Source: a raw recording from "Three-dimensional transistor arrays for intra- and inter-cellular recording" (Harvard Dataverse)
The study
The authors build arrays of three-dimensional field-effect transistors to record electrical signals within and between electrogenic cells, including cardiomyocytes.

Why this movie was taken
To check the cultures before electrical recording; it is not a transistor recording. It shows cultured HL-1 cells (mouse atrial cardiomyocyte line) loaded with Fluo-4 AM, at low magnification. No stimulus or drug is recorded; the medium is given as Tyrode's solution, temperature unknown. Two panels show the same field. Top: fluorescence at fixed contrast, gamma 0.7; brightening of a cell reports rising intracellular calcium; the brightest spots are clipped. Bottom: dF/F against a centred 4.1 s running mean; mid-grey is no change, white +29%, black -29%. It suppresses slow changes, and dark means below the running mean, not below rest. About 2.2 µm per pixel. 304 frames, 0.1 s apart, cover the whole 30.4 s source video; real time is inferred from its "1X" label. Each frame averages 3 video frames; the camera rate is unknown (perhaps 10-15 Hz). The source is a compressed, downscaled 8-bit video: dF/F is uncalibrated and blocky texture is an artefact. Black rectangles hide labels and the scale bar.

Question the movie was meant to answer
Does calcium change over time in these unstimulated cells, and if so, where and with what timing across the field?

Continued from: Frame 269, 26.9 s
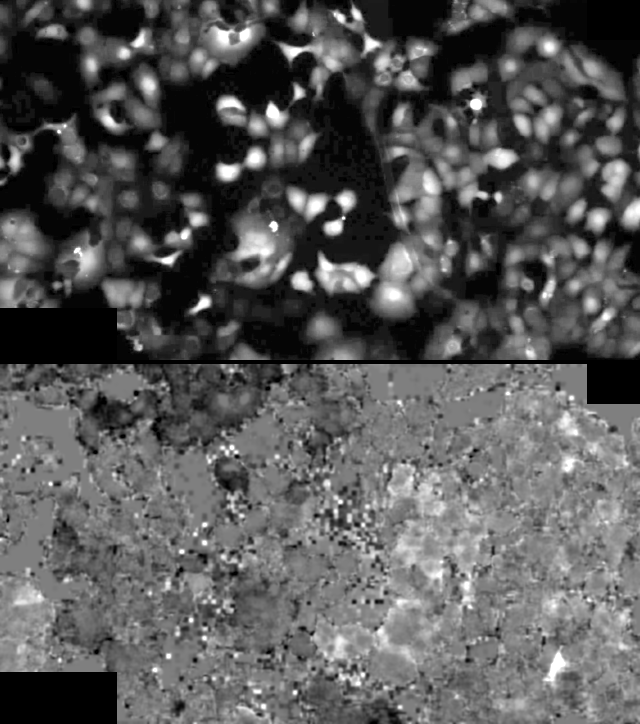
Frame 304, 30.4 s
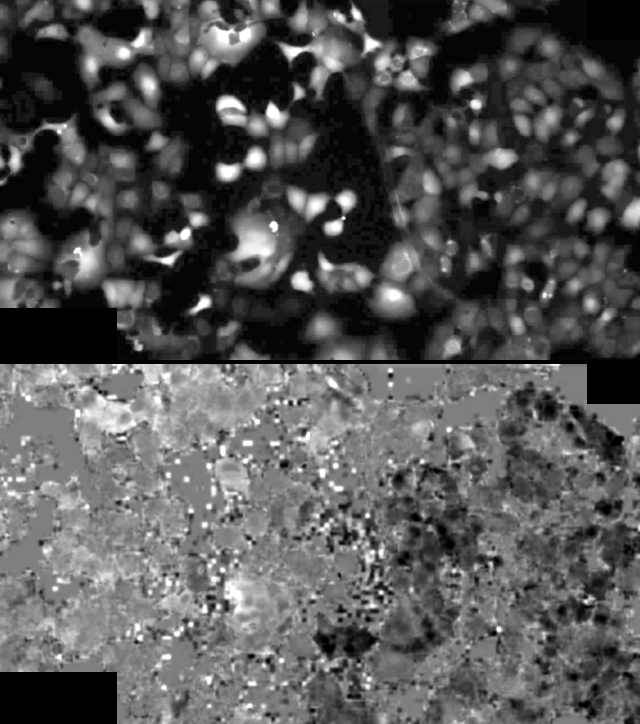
The upper region now leads the left side, while the right-hand population pauses again. After the omitted beat the upper-left cells and upper sheet fire at 27.1-27.2 s, slightly before the lower upper-centre cells and the pair, the reverse of their usual sequence. They are therefore probably able to start a beat themselves, and their failure near 26 s was temporary. The right side beats last at 27.4-27.6 s and then loses fluorescence steadily to the end, as it did when it fell silent at 13 s.

In the last recorded left beat, left-edge cells and upper-centre cells beside the gap, several hundred micrometres apart, begin to rise by 29.7-30.0 s. Upper-left cells and the pair follow at about 30.1 s, and the pair and upper sheet are strongly up by 30.3 s. The central-left cluster fires last, at 30.4 s, about 1.65 s after its previous rise, as the upper-left cells already fade.

This resembles the altered order near 20 s, but no right-hand beat precedes it, so right-side entry is not needed and a focus in the upper region is more likely. Overall, calcium cycles without a recorded stimulus in several weakly linked groups (the right side, the left edge and lower left, the pair with the central-left cluster, and the upper region), whose unsteady rhythms lock and drift, rather than in one synchronous sheet.

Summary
HL-1 atrial cells cycle calcium here without a recorded stimulus. In such cells, spontaneous depolarisation opens L-type channels, calcium entry triggers sarcoplasmic reticulum release, and SERCA and sodium-calcium exchange clear it; Fluo-4 shows only the calcium. Transients cross the right-hand population at roughly 2.5-6.5 mm/s, too fast for calcium diffusion and overlapping the slow end of gap-junctional conduction in HL-1 clones, 4-41 mm/s (PMC3938655), so electrical spread is likely.

Several groups keep their own rhythms. Up to 13 s the right-hand population beats about every 1.3 s and the separate pair with the central-left cluster about every 1.2 s, so the pair's lead grows from almost nothing at 1.1 s to about 0.5 s at 5.8 s and 0.8 s at 8.4 s, before it slips a whole beat by 10.6 s. The left edge and lower left keep a steady 1.3 s interval until 18 s, through the right-hand silence. The upper region (upper centre, upper sheet and upper-left cells) starts out of step with the pair, follows it from about 3.4 to 18.5 s, and leads it near 20-21 s and at the end. The right-hand cells usually lead from the lower right, are silent between beats at 13.0 and 18.4 s, then fire on average every 1.1 s until a last beat at 27.4 s.

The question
Yes: calcium changes repeatedly in many of these unstimulated cells, so the movie answers this clearly. The start of a second cycle is visible at 1.2 s, and the upper-left cells fire every 1.1-1.6 s to the end, with one omission near 26 s.

Location and timing are answered partly. At 1.2 s right-hand cells are raised while the central-left cluster is low; at 16.0 s left groups fire while the right is quiet; at 20.2 and 30.4 s the cluster fires late. The steady drift between groups shows local rhythms rather than one synchronous sheet. Sampling at 0.1 s cannot fix pacemaker sites or resolve rapid spread, voltage was not measured, and the uncalibrated signal cannot give calcium concentrations.

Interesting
1. Right-hand cells do not clear calcium between beats. In the pause from 13.0 to 18.4 s their fluorescence falls by half in 1.1-1.6 s and keeps falling for about 3-4 s, to roughly half its beating level. The first beat after the pause then loses only about a fifth of its rise before the next, so two beats rebuild the former level. The summation is clear in the signal; raised cytosolic calcium, slow nuclear calcium and dye binding could all contribute. Pacing at different rates with a low-affinity dye, with SERCA partly blocked, would separate them.

2. The right-hand population then recruits its whole area within about 0.2 s at 18.4-18.6 s. Intermittent pacemaker failure or exit block is plausible, with moderate confidence. Longer voltage recordings, and pacing during a pause, would test whether the tissue remains excitable.

3. Upper-left cells and the sheet omit one beat near 26 s although the upper centre fires, leaving an interval of about 2.3 s, then fire at 27.1 s slightly ahead of it. Conduction block followed by a local escape beat is likely but unproven. Fast voltage mapping, local pacing and partial gap-junction block could test it.

4. At 18.4 s calcium rises around dark centres, many of which peak about 0.5 s after the rim; one centre stays raised at 20.6 s as its surroundings fall. Slow nuclear exchange is likely, as in rat ventricular myocytes (PMC6373492), but nuclei are unlabelled here. Confocal imaging with a nuclear dye or nucleus-targeted calcium sensor would test it.

